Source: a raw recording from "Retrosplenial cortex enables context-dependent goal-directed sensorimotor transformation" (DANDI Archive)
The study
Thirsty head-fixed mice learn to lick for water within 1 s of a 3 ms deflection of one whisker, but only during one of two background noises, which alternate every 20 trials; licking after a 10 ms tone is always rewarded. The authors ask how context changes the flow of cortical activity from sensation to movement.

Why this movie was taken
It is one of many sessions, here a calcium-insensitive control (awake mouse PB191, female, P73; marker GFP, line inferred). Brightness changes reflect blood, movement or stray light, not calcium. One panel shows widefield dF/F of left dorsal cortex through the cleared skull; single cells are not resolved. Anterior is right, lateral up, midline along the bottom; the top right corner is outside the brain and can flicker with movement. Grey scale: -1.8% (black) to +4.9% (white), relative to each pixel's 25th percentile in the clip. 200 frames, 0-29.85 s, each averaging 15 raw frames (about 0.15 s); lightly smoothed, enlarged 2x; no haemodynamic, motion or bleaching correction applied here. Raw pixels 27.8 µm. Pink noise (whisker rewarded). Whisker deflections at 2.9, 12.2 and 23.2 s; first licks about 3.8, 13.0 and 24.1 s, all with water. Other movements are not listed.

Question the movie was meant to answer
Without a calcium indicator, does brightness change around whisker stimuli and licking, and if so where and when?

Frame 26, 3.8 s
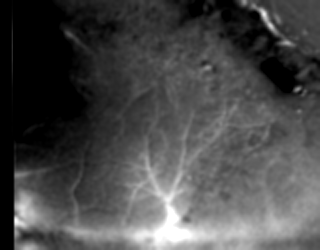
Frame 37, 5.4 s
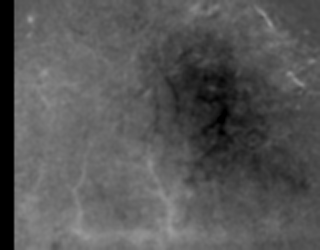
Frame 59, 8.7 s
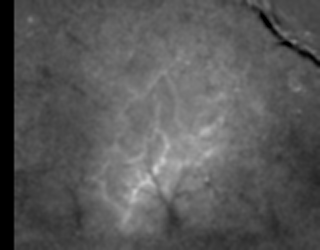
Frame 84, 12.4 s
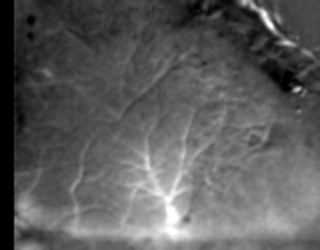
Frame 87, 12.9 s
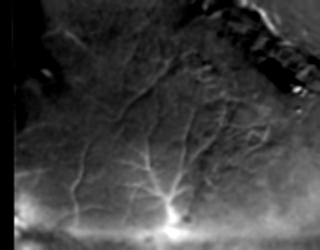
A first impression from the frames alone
Most fast disturbances begin while the medial artery is in its bright, probably constricted state. Seen: the winding vessel and its surroundings are bright at 2.5, 9.3, 11.8, 18.9 and 22.9 s, just before disturbances near 3.3, 9.8, 12.0, 19.1 and 23.4 s. The episode at 28.1 s is an exception, with a dark patch at the artery's base. My notes treated constriction and disturbance separately. Inference: arteries may narrow during quiet rest, and movement or a trial then ends it. If trials start only after a period without licking, stimuli would systematically land on a low-blood baseline. A shared arousal rhythm could set both arterial tone and movement. Five cases in one clip may be coincidence.

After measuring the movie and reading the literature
Bright artery before movement: mostly post-movement recovery
In this one clip a brain-surface artery looked bright before most movements (7 of 10), but it was so before only 14 of 25 in three other clips, and the simplest, not fully proven, reason is that it darkens after many movements and recovers during rest.

What cannot be settled first: artery diameter, pupil and face movement are not in these clips, so cause is inferred. The proposed rule also fails to generalise: across four calcium-insensitive clips the artery was above its median before 21 of 35 movement onsets.

The first reader saw a winding medial artery turn bright before movement disturbances. In this clip that is largely right. A mask drawn from unrelated dark frames shows the artery brighter than its flanks before all five named events, and above its clip median before four of them. Among all ten detected onsets the count is seven, and one onset, at 16 s, falls near the very bottom. Shifting the trace in time gives p from below 0.01 to 0.08 depending on threshold.

An ordinary account fits best. The artery darkens 1.2-3 s after nine of ten onsets here, and brightens with time at rest. Darkening of GFP by added blood and arteriole dilation with movement are published. Movements spaced by several seconds would then land on a recovered artery. In mouse PB201 the territory stays bright for about eleven seconds without a detected movement, and pooled onset rates are flat across thirds of artery brightness, 10/140, 13/140 and 12/141. A bright artery by itself therefore does not announce a movement in this sample.

Several results go against a tidy version. Over all clips darkening follows 21 of 32 onsets, where base rates predict about 15-16, and only 3 of 9 in PB194. The rise with rest is absent in this mouse's other session (rho 0.08). Quiet moments matched for elapsed rest do not remove the effect in this mouse: 14.0±6.9 and 10.7±7.5 percentile points remain in its two sessions, while PB194 shows the reverse (-21.5±7.8). An arousal rhythm in this mouse remains possible.

Processing matters for the dark phase. The display clips to black, covering nearly the whole artery mask in the darkest frames, and the 25th-percentile baseline and 15-frame averaging hide absolute level and fast onset order. Ranking clipped frames as darkest kept the main results. Clipping cannot by itself make the bright pre-onset vessel.

The stimulus inference is reasonable for these trials: 10 of 12 stimulus or catch times had artery percentiles above 50, mean 67, range 21-96. The paper requires 2-5 s without licking before each trial, and subtracts the preceding 250 ms in its evoked maps. Whether vascular recovery affects its pre-stimulus correlations was not tested.

The nearest opened paper, PMC12119086, already reports movement-related GFP occlusion. The remaining novelty is one clip's pre-onset sampling. The decisive test is the full session with pupil and face video.

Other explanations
1. Shared arousal rhythm sets both artery tone and movement (about 0.12). For: time-matched excess in PB191, two sessions, 1.4-2 sem each. Against: PB194 reversed, PB201 null with n = 2, pooled rate flat. Pupil test could not be run.
2. Coincidence or selection of cases (about 0.12). For: 5 of 10 onsets were listed; 21/35 pooled; circular-shift p depends on threshold (0.00-0.08 main; 0.01-0.90 PB194). Against: main p mostly at or below 0.03.
3. Motion, clipping or display processing creates the brightness (about 0.04). For: displacement gives relief along vessels, and black clipping distorts the dark phase. Against: the pre-onset frames show little relief, brightening builds over 2-3 s, and it survives ranking clipped frames.
4. The vessel is a vein (about 0.02). Identity rests on shape; a V-shaped vessel is dark at some bright-artery times, but the two are uncorrelated in quiet frames (-0.06), which does not help.

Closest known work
Nearest, opened in passages: PMC12119086. Same: GFP changes in mouse cortex at movement onset, linked to vessel dilation, widefield included. Differs: passages read do not ask whether vessel state precedes onset. Left as new: only the pre-onset sampling in one clip, which does not generalise here.
PMC7556878 (opened, passages): locomotion dilates pial arterioles from a stationary baseline; measured diameter, no task.
PMC8802326 (opened, passages): fidgeting drives much spontaneous vascular signal; a methods guide.
PMC9010417 (opened, passages): locomotion timing alters whisker-evoked haemodynamics and delays return to baseline; no lick-free rule.
PMC11931294 (search abstract only): locomotion reduces the haemodynamic signal of large veins.

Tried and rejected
My first draft said the artery darkens 'after each movement'; event counts gave 21 of 32, so that was withdrawn. Lateral-edge frame difference failed in PB201 and was replaced by whole-image high-passed difference. Territory brightness gave p = 0.003 against unmatched quiet moments in the main clip but 0.10, 0.92 and 0.19 elsewhere, and mixes in motion. The first PB194 mask lay off the artery and was remade. PB194's circular-shift p runs from 0.01 to 0.90 with threshold. Clipped frames had produced a false upward jump near 8 s in the same mouse's other session. PB201's 14.7-s quiet interval dominates its rho of 0.95. GCaMP movies were not opened because calcium confounds artery brightness.

